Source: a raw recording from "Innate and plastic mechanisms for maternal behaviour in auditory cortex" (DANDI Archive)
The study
Mouse pups away from the nest emit ultrasonic distress calls, and virgin females can learn to retrieve them while co-housed with a mother and litter. The authors imaged calcium in excitatory or inhibitory auditory cortex neurons of female mice during pure tones, recorded pup calls and calls morphed in tempo, to ask how much cortical sensitivity to pup calls is innate and how experience and oxytocin shape it.

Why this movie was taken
It is one of many recordings from controls for repeated call exposure under the microscope. This pup-naive C57BL/6 virgin, never co-housed with pups, is on day 3 of 3 consecutive imaging days. Calls with changed inter-syllable intervals were played; sound times are not stored. In vivo two-photon imaging of excitatory neurons; a cell brightens as calcium rises with firing. The indicator is not named. One grey panel, 3.9 frames per second, 59.14 s, from raw frames 32-265 of 1220. Three-frame running mean (0.8 s) and slight smoothing blur fast events; contrast is fixed. No motion or bleaching correction, so shifts of the whole picture may be movement. Scale not recorded; orientation may be rotated or mirrored. Not chosen for its content; it may be uneventful.

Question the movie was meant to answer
Do excitatory neurons in a pup-naive female's auditory cortex change in brightness while tempo-morphed calls are played, and if so which cells, when and how strongly?

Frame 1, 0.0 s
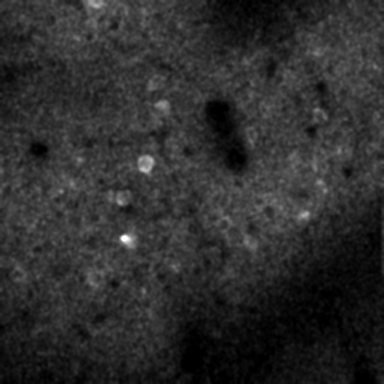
The excitatory neurons of this virgin female's auditory cortex sit in a mesh of dendrites and axons whose pooled indicator signal gives the diffuse glow between cell bodies. Sound reaches such neurons through thalamic and intracortical synapses. When they spike, voltage-gated channels admit calcium, which the indicator reports as a rise within a fraction of a second and a slower decay. In auditory cortex generally, only a sparse subset fires to any one sound, and local inhibition keeps responses brief. The experiment asks whether cells in a female without pup experience follow calls whose syllable intervals have been altered.

At this moment most neurons appear quiet, their somata barely rising above the neuropil. One soma stands out as a ring with a dimmer centre, as expected of an indicator excluded from the nucleus, and a fainter pair lies nearby. The brightest object is a compact spot against a softer patch; it could be an active cell, but a strongly expressing or unhealthy cell, or debris, would look the same in one frame. The elongated unlabelled gap is probably a blood vessel, and the dark margin may lie under a surface vessel or outside the labelled tissue. Resting brightness also reflects expression, so firing must be judged from change.

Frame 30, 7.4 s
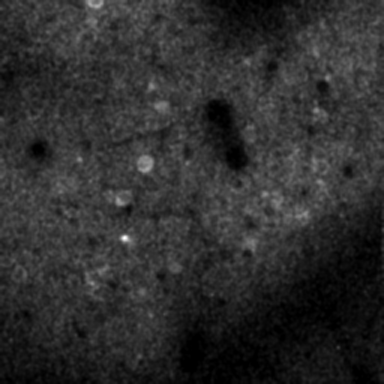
The ring-shaped neuron fires a strong burst, and it is not the only active cell. Between 1.5 and 2.6 s its soma climbs from a dim ring to display saturation, stays there at 3.6 s, then fades through 4.9 and 6.1 s to about its starting level by 7.4 s. This fast rise and slower fall fits calcium entering during a train of spikes, then being pumped out and released by the indicator; saturation hides the true peak. Around 2.6 to 3.1 s a thin process, probably a dendrite, lights up beside the soma, as expected if spikes also admit calcium there.

A fainter soma toward the large vessel had already flashed, peaking near 1.3 s and fading over about two seconds, which looks like a smaller burst in a second cell. The compact spot and its soft patch brighten from 2.0 to 3.1 s with the ring-shaped neuron, then lose that gain by about 5 s. The soma lying between them stays level, so shared firing explains this better than focus, and the spot is probably part of a living neuron. A few cells active among many quiet ones fits sparse cortical firing, but without sound times this could be call-evoked or spontaneous.

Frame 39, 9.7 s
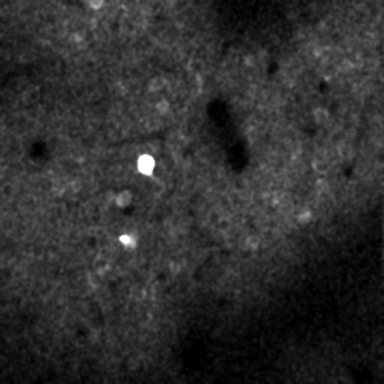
The same neuron fires a second strong burst, roughly seven seconds after its first, so enough calcium had been cleared for it to respond fully again. Its soma stays dim through 9.0 s, becomes a bright ring at 9.2 s and saturates by 9.7 s. The dim centre at 9.2 s fits calcium rising in indicator-filled cytoplasm around a nucleus with little indicator; saturation then hides that contrast. A thin process, probably a dendrite, emerges from the soma's tapered pole as calcium rises there too.

The compact spot and its soft patch begin rising at 9.2 s as well, and the spot is near saturation by 9.7 s. The soma lying between the two barely changes, so a general focus change cannot explain this. The spot also rose with the ring-shaped neuron's first burst, which suggests two cells that sometimes receive a common input. It can also act alone: it had a smaller rise and fall between 7 and 8.7 s while the ring-shaped neuron was still dimming.

The recurrence could mean these cells respond to repeated calls, but two shared events without sound times cannot rule out spontaneous firing.

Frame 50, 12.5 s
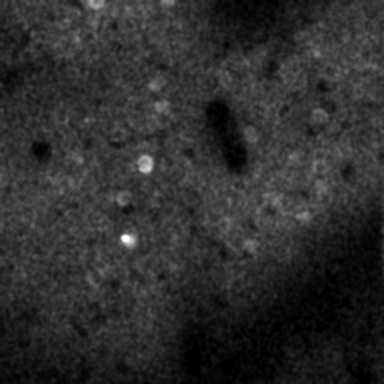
The bursting neuron is now recovering: firing has stopped or fallen sharply, and its calcium is being pumped out of the cytoplasm and into stores. Its soma is still saturated at 10.2 s, shows internal structure by 10.8 s, then dims quickly to 11.3 s and more slowly to 12.5 s. The thin process is no longer visible. The soma has no renewed rise, so this second event looks like one discrete burst, though the slow indicator could hide a few late spikes.

The compact spot and its soft patch keep gaining brightness until about 10.8 s, when the neuron is already fading, and only then shrink. The two started together, so this later peak suggests that the spot's cell spiked for longer, not that the spot is inert. The patch follows the spot up and down, as expected if both belong to one cell.

A cell at the edge of the field flashes near 11.8 s and fades within about a second, a separate brief activation. A faint ring-shaped soma becomes clearer beside the large vessel as the neuron's neighbour dims; those slight changes are more likely focal than new firing.

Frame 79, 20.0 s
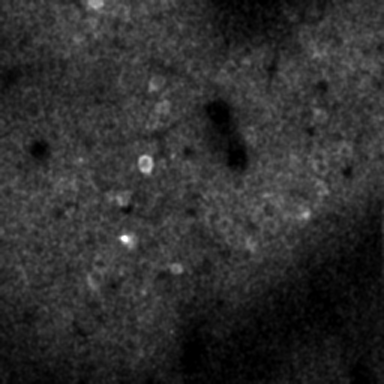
Activity passes between cells while the bursting neuron is quiet, and it then begins a third response. The fainter soma toward the large vessel fires again first, peaking near 13.6 s and fading by about 15 s. The cell containing the compact spot then bursts: spot and patch brighten together from 14.8 s, saturate the spot by 15.6 s and decline over the next three seconds. The soma next to it changes little, so this is calcium entry rather than refocusing.

The bursting neuron's soma sinks almost into the neuropil by 14.6 s, regains a trace around 16 s and is faint at 18.7 s, so it does not join the spot's burst in any strong way, unlike before. It is a bright ring at 20.0 s, with calcium again filling the cytoplasm around the nucleus. The ring is not yet saturated, so this may be a weaker burst or one still rising. Its onsets are now about 7 and then nearly 11 s apart: no fixed period, which fits either irregularly timed calls or spontaneous bursts.

A small soma beyond the spot brightens within the same quarter second at 20.0 s. It had been flat and the surrounding tissue still matches its earlier appearance, so it is probably a co-active cell.

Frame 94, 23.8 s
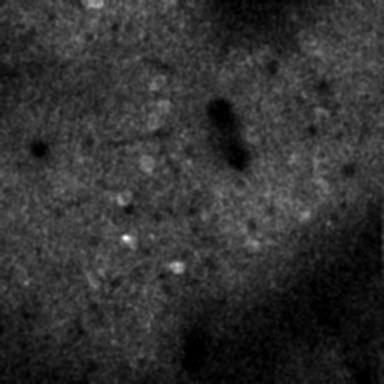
The bursting neuron completes a third, weaker burst and clears its calcium again. Its ring brightens well beyond its 20.0 s level by 20.5 s, then fades through 21.2 and 22.0 s to only slightly above the neuropil by 23.8 s. The nuclear centre stays discernible even at the peak, whereas the first two bursts saturated the whole soma. Fewer spikes would explain this, though a small focal offset could also lower the peak.

The small soma beyond the compact spot peaks with the bursting neuron at 20.5 s and fades with it, so the two shared this event. It is barely visible from 22.0 to 23.0 s, then becomes clearly brighter than before at 23.8 s, while the bursting neuron is near its floor. A calcium rise in under a second fits new firing, this time without the bursting neuron. The compact spot dims slightly and the tissue slips a little sideways at the same moment, but a small movement would not nearly double one soma and leave its neighbours level. The spot's cell shows only slow, modest changes through this interval.

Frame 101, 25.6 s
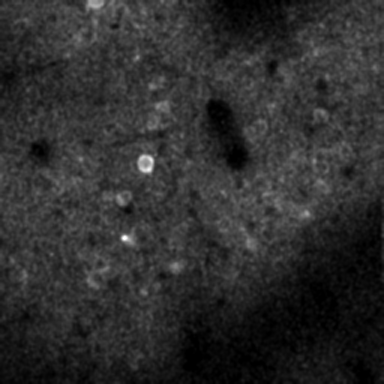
The small soma beyond the compact spot fires a clear burst that coincides with a brief, wider wave of activity. It climbs to near saturation by 24.3 s and falls to a faint patch by 25.6 s. Around 24.1 s the fine neuropil around it brightens too, with bright points and short processes, including a beaded process near the dark margin. The bursting neuron and its neighbour stay level, and the compact spot dims, so this is not a general gain in brightness. A slight sideways slip occurs here, but it brightens nothing in proportion to this soma. The neuropil signal probably reports many axons or dendrites active together with this cell, as a shared input would produce.

As this cell clears its calcium, the bursting neuron begins a fourth response. It is near baseline at 24.3 s, brighter by 25.1 s and a sharp ring at 25.6 s, between five and six seconds after its third onset. The two cells rose together at 20 s but are now staggered by more than a second, which argues against one shared trigger with equal delay. They could prefer different sounds or moments within a call sequence, or fire spontaneously; without sound times these cannot be separated.

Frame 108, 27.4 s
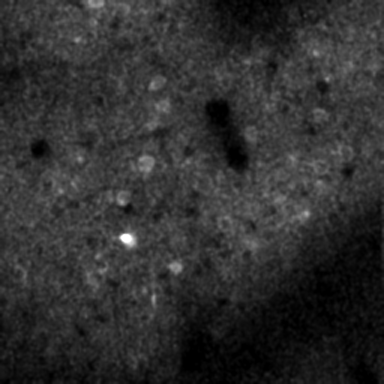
The bursting neuron ends its fourth burst as the cell of the compact spot begins a strong one. The ring gains slightly to 26.1 s, drops sharply by 26.6 s, then fades slowly to a dim soma by 27.4 s. The centre stays darker than the rim at the peak, so this burst, like the third, probably involved fewer spikes than the first two.

The compact spot is weak at 26.6 s, then it and its soft patch swell until the spot saturates by 27.4 s. The bursting neuron's neighbour and the surrounding tissue keep their appearance through this rise, so calcium entry in a real cell explains it better than a shift in depth. The small second cell recovers moderately over the same second, which suggests that it and the spot's cell shared some drive while the bursting neuron was still clearing calcium.

A short process near the dark margin lights up with the spot. It could be a neurite of the same cell or an axon driven at the same time; its dim trace during the spot's earlier bursts near 10 and 15 s favours a real link.

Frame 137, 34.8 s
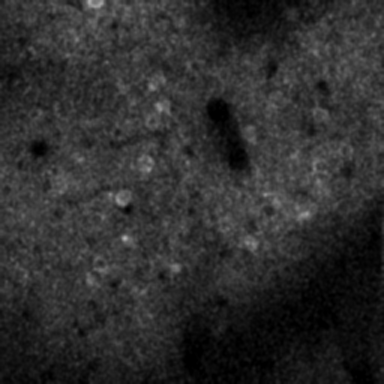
The small second neuron fires its strongest burst so far, within a brief event that recruits many other structures. Its soma is faint at 28.7 and 30.0 s, saturates before 31.2 s, then fades through 32.3 and 33.5 s to a weak patch by 34.8 s. At about 30.7 s the beaded process near the dark margin lights up with it, as it did with this cell's burst at 24 s. It is probably this neuron's own axon or dendrite, or a fibre driven by the same input.

Bright points across the field and a soma beside the far dark margin flash at 30.7 to 31.2 s. The static tissue still matches its usual appearance, so they are more likely active than newly in focus. The bursting neuron gains only a slight, brief rise at 31.2 s, well short of a burst, so shared recruitment is partial.

The compact spot and its soft patch saturate from about 27.6 s, begin to fade after 28.7 s, rise again at 31.2 s with this event, then shrink to a weak remnant by 34.8 s. Two rises and a slow decline against steady neighbours are what calcium entry and clearance predict, so inert debris is very unlikely. Call-evoked and spontaneous firing remain inseparable.

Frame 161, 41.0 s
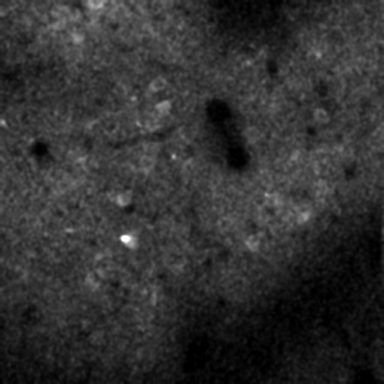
The three main neurons fall quiet while other cells fire, and then the third one bursts again. Around 36.1 s a cell at the edge of the field brightens strongly, and a ring-shaped soma far from the main cells, the soma beside the far dark margin and several tiny points flash with it. Another set of points follows near 37.8 s. Each is mostly gone about a second later. Several separate structures rising together while neighbours hold still fits a shared input to a different subset of cells and neurites.

The compact spot and its soft patch finish fading into the neuropil by about 38 s, then both climb from 40.2 s until the spot is saturated at 41.0 s. That is what calcium entry during a spike burst predicts after clearance. The spot may be a thick dendrite or part of a soma crossing the plane, with the patch as the dimmer remainder of the cell.

The two cells that burst earlier show no comparable rise, so this third cell can fire without them. Many short processes and points also appear at 41.0 s. The tissue changes slightly then, so movement may contribute, but no stationary soma gains nearly as much as the spot. Without sound times, none of this can be tied to calls.

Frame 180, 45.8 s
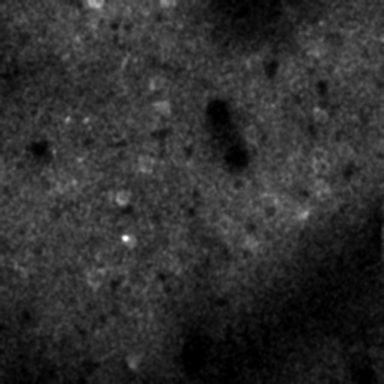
The third neuron completes a prolonged burst and then clears its calcium. The spot and its soft patch keep brightening after 41.0 s and merge into one saturated body at 42.5 s. Both then shrink steadily through 43.5 and 44.3 s, leaving a small bright core on a dim patch by 45.8 s. A rise lasting well over a second suggests continued spiking, and the slower decline fits calcium extrusion and indicator release. The nearest ring-shaped soma stays nearly constant, so focus alone cannot explain this time course. The core probably outlasts the patch because it started brighter or holds more indicator. The short process near the dark margin that lit with this cell's burst at 27 s is bright again from 41 to 42.5 s, which strengthens its link to the cell.

Other cells join weakly. The small second neuron has a modest rise at 41.7 to 42.0 s, gone a second later, and the soma beside the far dark margin brightens near 42.2 s. Another small soma, between the dark margin and the edge of the field, brightens by 42 s and stays so to 45.8 s. The first bursting neuron takes no part. Two tiny points, probably neurites or boutons, appear at 45.8 s and could be active or newly in focus.

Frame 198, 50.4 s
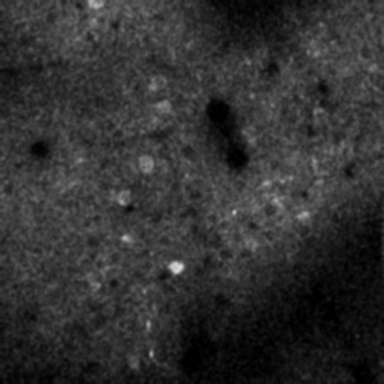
The first bursting neuron fires a strong fifth burst after about 20 seconds without one, so its long silence was not loss of the cell or its ability to respond. Its soma goes from barely above the neuropil at 45.8 s to saturation at 46.6 s, and its thin process, probably a dendrite, brightens too. Its calcium then clears: internal structure re-emerges from 47.4 s and the soma fades to a weak outline by 50.4 s. The adjacent soma holds nearly steady, which argues against focus as the cause.

The small second neuron then fires, jumping from a faint patch at 49.7 s to a bright soma at 50.4 s. At 25 s it fired before the bursting neuron and now it follows by about four seconds, so these two cells show no fixed order of recruitment.

Also at 50.4 s, a row of bright points and a patch near the dark margin light up. The row is the beaded process that flashed with this neuron's bursts near 24 and 31 s. A third match makes shared activity much likelier than chance focus, and the row is probably a neurite of this cell or of a close partner. Points elsewhere in the neuropil brighten too, so this is again a wider event. The third neuron shows no new burst. Call-evoked and spontaneous firing remain inseparable.

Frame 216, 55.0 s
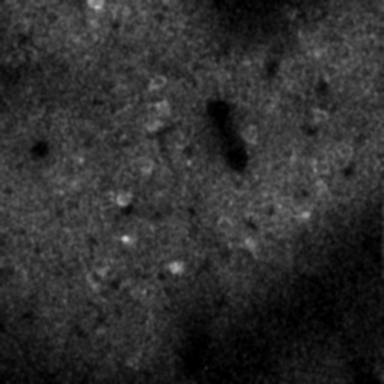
The small second neuron completes a strong burst, clears its calcium and then begins a modest second rise. Its soma climbs from bright at 50.4 s to saturation by 50.9 s, so spiking probably continued past the first jump. It then fades quickly to 52.7 s and more slowly to a weak patch by 54.3 s, as expected when calcium entry stops and pumps and stores take over. By 55.0 s it is clearly brighter again, which suggests a few new spikes. A ring-shaped soma beside the large vessel sharpens at about the same moment, so a slight focal change may add to it.

The first bursting neuron keeps fading and does not join in, so these two cells fire separately here. The third neuron shows small rises around 51 s and again near 54.8 s, the first with its soft patch swelling as well. Both are far weaker than its earlier bursts, but each comes within a second of a rise in the second neuron, which hints that they sometimes share weak drive.

The points near the dark margin are largely gone by 51.2 s, before the second neuron's soma has faded. Thin processes usually clear calcium faster than somata (in other cortex, PMC6974354), so this fits neurite activity. With no sound times, the second cell's firing cannot be linked to calls.

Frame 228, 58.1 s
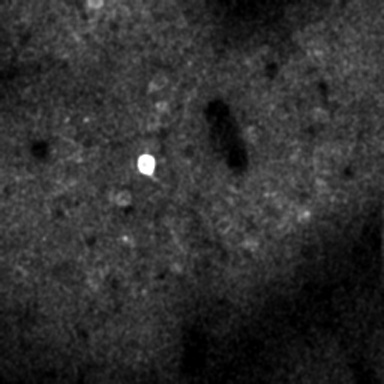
The first bursting neuron fires a strong sixth burst, about 12 seconds after its fifth began. Its soma is still a dim ring at 57.6 s but almost fully saturated by 58.1 s, with only a trace of the darker nuclear centre left. The thin process at its tapered pole, probably a dendrite, brightens too. The adjacent soma gains no comparable brightness, so spiking explains this jump far better than refocusing.

The small second neuron fades from 55.6 s to a weak patch by 58.1 s. This decline fits calcium clearance and supports a real but modest second rise. The third neuron stays quiet.

A ring-shaped soma across the large vessel brightens from 56.1 s, peaks around 56.6 s and fades by 58.1 s. Its rise is about half its resting brightness with no change in its neighbours, so it is probably another of the cells that fire only occasionally. Tiny points and neurites emerge at 58.1 s as the vessel's outline changes. At least one of the points also lit at 45.8 s, so it is a lasting structure, either active or newly in focus. The bursts remain irregular, and the main cells join each other only at times; without sound times, call responses are unproven.

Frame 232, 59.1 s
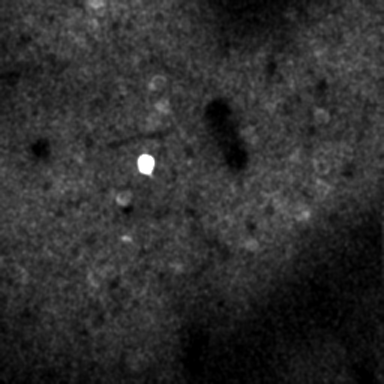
The first bursting neuron is still holding high calcium as the recording ends, so its sixth burst probably continued past 58.1 s. Its last trace of a darker nuclear centre is gone by 58.4 s and the soma stays saturated to 59.1 s, which hides the true peak and any early decline. The thin process, probably a dendrite, is clearest around 58.6 s and then shortens. Calcium may clear faster there, because a thin process has more membrane for its volume, but tissue movement could also take it out of plane.

A small movement is likely: a fine vessel-like line sharpens while the tiny points and neurites fade together, which weakens the case that those were active. The second and third neurons show no new burst.

Over the minute, three excitatory neurons fired strongly and repeatedly, sometimes together but in no fixed order, while several others and some neurites joined in brief events. This pup-naive cortex is clearly active, but without sound times, tuning to altered calls remains untested here.

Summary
Excitatory neurons in this pup-naive auditory cortex fire sparsely. Synaptic input drives spikes, spikes admit calcium, and the indicator brightens quickly, then fades as pumps and stores clear the calcium. Most somata stayed near the neuropil glow, while three neurons, one of them probably only partly in the plane, carried most of the strong activity. The first, a ring-shaped soma with a nucleus low in indicator, burst near 2, 9, 20, 25, 46 and 58 s. Its third and fourth bursts were weaker, about 20 s of silence preceded the fifth, and its soma was still saturated at 59.1 s. The second, a small soma, fired near 24, 31 and 50 s, with modest rises near 20, 27, 42 and 55 s. The third, seen as a compact spot with a soft patch, rose near 2 s and burst near 9, 15, 27 and 41 s, with a further rise near 31 s. A few other somata fired once or a few times, for example near 1.3 and 13.6, 36 and 56.6 s. Brief events near 24, 31, 36, 41 and 51 s lit many points and processes together. Neighbouring cells held steady through the main bursts, so movement cannot explain those, though it may add to faint changes near 24, 41 and 58 s.

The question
The movie answers this partly. Some excitatory neurons clearly change brightness. The first neuron goes from a ring at 0.0 s and a faint soma at 50.4 s to saturation at 59.1 s. The second is bright at 50.4 s and nearly gone by 59.1 s. The third is saturated at 27.4 s but a small remnant at 50.4 s. Event times are good to about a second, but clipping hides the strongest peaks, so strength can only be ranked roughly. Whether tempo-morphed calls caused any event is not answered: sound times are missing, no silent period is identified, and spontaneous firing would look the same. The same three cells also burst irregularly in two other recordings of this field from the same animal and imaging day, one of them with prototypical calls, so their firing is not peculiar to this stimulus set or recording.

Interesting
1. The first neuron's bursts varied: some saturated the soma, while those at 20.0 and 25.6 s left the nucleus visible. This could mean different spike counts, perhaps for different intervals or brain states. I am fairly sure of the variation, but not of its cause. Unclipped, motion-corrected traces aligned to sound and pupil size would test it.

2. The main cells were neither locked together nor strictly separate. The first and third rose together near 2 and 9 s, the first and second near 20 s, and the second and third near 27 and 31 s, yet other bursts were solitary, and the second neuron preceded the first near 25 s but followed it near 50 s. Over the whole minute the overlap between any two was not clearly more than chance, with few events to judge by. They may share some inputs and differ in tuning. Longer recordings, in silence and with calls, would test it.

3. Two processes near the dark margin each followed one cell. A beaded row lit with the second neuron near 24, 31 and 51 s, and a short process nearby lit with the third near 10, 27 and 42 s. Both pairings recur in the two other recordings of this field. They are probably neurites of those cells, or of partners with the same input; confidence is good for the link, low for its anatomy. Fast volume imaging or filling single cells would trace the connection.

